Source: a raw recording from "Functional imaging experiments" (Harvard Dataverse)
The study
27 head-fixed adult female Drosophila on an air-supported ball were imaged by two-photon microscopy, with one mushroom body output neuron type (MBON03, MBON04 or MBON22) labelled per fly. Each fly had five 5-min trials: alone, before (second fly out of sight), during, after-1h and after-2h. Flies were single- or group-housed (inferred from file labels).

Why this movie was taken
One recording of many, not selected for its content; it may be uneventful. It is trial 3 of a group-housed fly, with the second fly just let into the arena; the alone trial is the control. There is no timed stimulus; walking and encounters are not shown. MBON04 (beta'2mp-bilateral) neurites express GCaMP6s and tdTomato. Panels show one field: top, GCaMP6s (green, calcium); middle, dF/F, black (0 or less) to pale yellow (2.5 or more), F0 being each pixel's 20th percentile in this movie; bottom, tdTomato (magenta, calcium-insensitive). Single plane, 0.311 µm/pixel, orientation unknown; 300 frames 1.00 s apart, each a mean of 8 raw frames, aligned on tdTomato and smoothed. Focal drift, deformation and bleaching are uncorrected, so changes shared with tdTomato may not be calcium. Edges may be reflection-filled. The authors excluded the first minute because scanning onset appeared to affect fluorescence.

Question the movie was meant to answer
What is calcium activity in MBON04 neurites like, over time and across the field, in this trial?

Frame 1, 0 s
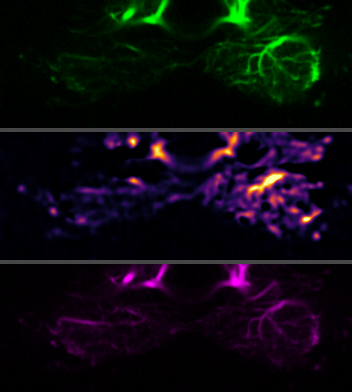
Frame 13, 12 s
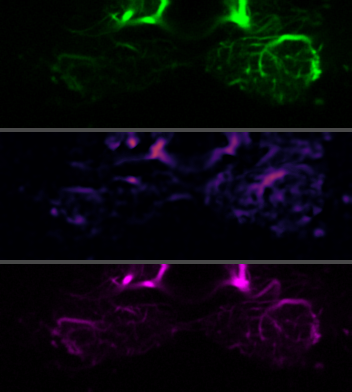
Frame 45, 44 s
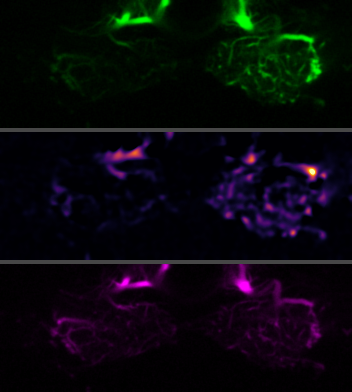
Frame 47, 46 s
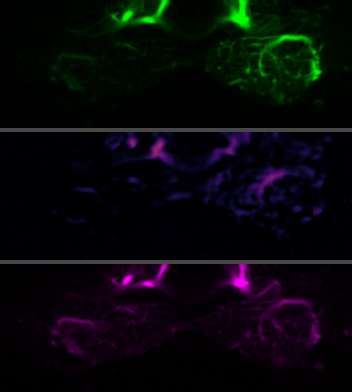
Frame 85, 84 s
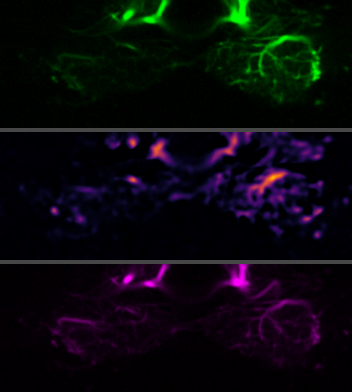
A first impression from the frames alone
A strong left-right GCaMP6s difference in the arbors that is nearly absent in the midline processes they adjoin. One arbor is bright in GCaMP6s throughout, while the opposite arbor stays dim although tdTomato outlines it clearly. The notes give about a fourfold difference in GCaMP6s/tdTomato in the arbors but only about 10% in the unsaturated parts of the two midline processes, and the arbor difference was present in the same fly's earlier trials. If simple expression differences between two cells were the cause, I would expect the thick processes to differ too. That leaves arbor-specific resting calcium, different neurite types (dendrite versus axon) in the same plane, mixed contributions of the two cells to each arbor, or depth and optics. It is not a response to the second fly.

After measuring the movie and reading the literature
One mushroom-body arbor looks greener than its twin
In all five recordings of one fly, the calcium sensor is about four times brighter, relative to a red structural marker, in one side's nerve arbor than in the other's, while the thick midline fibres match to within about 13%; unequal dye amounts in the two cells is the leading explanation, but it is untested.

The cause is untested: calcium saturation, single-cell labelling and a z-stack are not available, and only one fly could be opened. Two tests that could be run went against the simplest form of my explanation; they are given below.

What is seen is firm for this fly. The right arbor has about four times the GCaMP6s/tdTomato ratio of the left (2.24 vs 0.55), with equal tdTomato brightness. With masks redrawn in each frame, the fold is above 3 in 300 of 300 frames in 5 of 5 trials, including focus jumps. It is present when the fly is alone, so it is not a response to the second fly. The midline processes differ by 3-13% in 5 of 5 trials, and by -5 to +8% in the dimmest unsaturated pixels. The bridge between them, seen right across in five frames of three trials, has a similar ratio (1.51-1.75 in frame 186), slightly higher on the right.

The first reader argued that unequal expression should also show in the thick processes. That does not follow: MBON04 is one cell per hemisphere and sends dense axons to both hemispheres. Tracts carrying both cells would average them, and tract ratios lie between the arbors' in 5 of 5 trials. Unequal reporter balance, or an extra labelled MBON type, could then suffice; earlier MBON04 drivers label other MBONs. Mixing is inferred, and the driver is unknown to me.

Against this: a passive mixture predicts process fluctuations of 0.043-0.080, and 0.013-0.016 is observed in 5 of 5 trials. The tracts therefore have separate calcium dynamics or different fibres. Pure scaling predicts equal fractional fluctuations, but the bright arbor's are 0.49-0.74 of the dim one's in 5 of 5. A steady green pedestal or raised resting calcium may contribute. The fitted mixing share varies (0.58-0.87), and the left entry process is intermediate in only 2 of 5 trials.

Display contrast is common to both sides and cannot create the fold. Smoothing could blend neighbouring neurites, and one plane cannot represent a whole arbor.

The dataset record does not mention the difference. The source paper was not found, so its Methods and figures are unread. The nearest opened paper, PMC4273437, gives the anatomy in fixed tissue; what remains new is only the size and persistence of this ratio in one living fly.

Judgement: a technical caution that raw baselines should not be compared between sides without calibration. Reporter imbalance leads at about 45%; raised resting calcium, at 15-20%, is not excluded.

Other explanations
1. Higher resting calcium in one arbor (about 20% as main cause). FOR: bright side fluctuates proportionally less in 5/5 trials; the processes are dynamically separate from the arbors. AGAINST: fold stays 3.5-4.3 across five trials over more than 2 h. A steady non-calcium green pedestal would give the same damping.
2. Different neurite types or unequal mixtures in one plane (about 18%). FOR: MBON04 has dendrites and axons; trunks differ in ratio from nearby neurites. AGAINST: arbors look like mirror-image meshes; fold above 3 in 300/300 frames of 5/5 trials through focus jumps.
3. Depth, optics, saturation or display (about 5%). FOR: single plane, large focus jumps. AGAINST: equal tdTomato, unsaturated pixels agree, and adjacent neurites differ.
4. Response to the second fly (about 1%). AGAINST: present alone and before.
About 11% is left unassigned.

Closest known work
NEAREST, opened in passages: PMC4273437 (Aso 2014). Same: MBON04 anatomy, sparse dendrites in beta'2mp and dense bilateral axons, and labelled MBON types that depend on reporter site in another line. Differs: fixed anatomy, no calcium, no left-right reporter ratio. Left as new: only the in vivo size and persistence of the ratio difference in one fly.
PMC10945696 (passages opened). Same: earlier MBON04 drivers label other MBONs. Differs: no two-colour ratio.
PMC7909955 (passages opened). Connectome of MBON04, including axo-axonal inputs; no imaging asymmetry in the passages read.
PMC4416108 (passages opened). Calcium imaging of related MBONs with hemispheres treated as independent n and dF/F only; raw left-right baselines not reported in the passages read.
PMC12889419 and PMC13537232 (seen in search only). Larval left-right odor responses; a different question.

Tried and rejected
Saturation as the cause of equal midline ratios: rejected in 5/5 trials (R/L 0.95-1.08 in the dimmest process pixels). Green black-level cut: unlikely (ratio near flat over tdTomato bins). Mask misplacement during focus jumps: rejected (per-frame masks, fold above 3 in 300/300 frames of 5/5). Scan onset: difference lasts the whole trial. Social response: present in alone and before. Passive mixing of arbor signals in the processes: not supported in 5/5. Pure scaling by expression: not supported in 5/5. My eight-frame bridge average: withdrawn, replaced by single frames. "Intermediate trunks on both sides": withdrawn for the left, true in only 2/5. Another fly: not offered. One further search was refused because the allowance was used.
Processing: display contrast is shared by both sides within a movie, so it cannot make a left-right fold; smoothing can blend neighbouring neurites and produce some intermediate ratios; averaging 8 raw frames hides fast events; a single plane cannot give whole-arbor ratios.

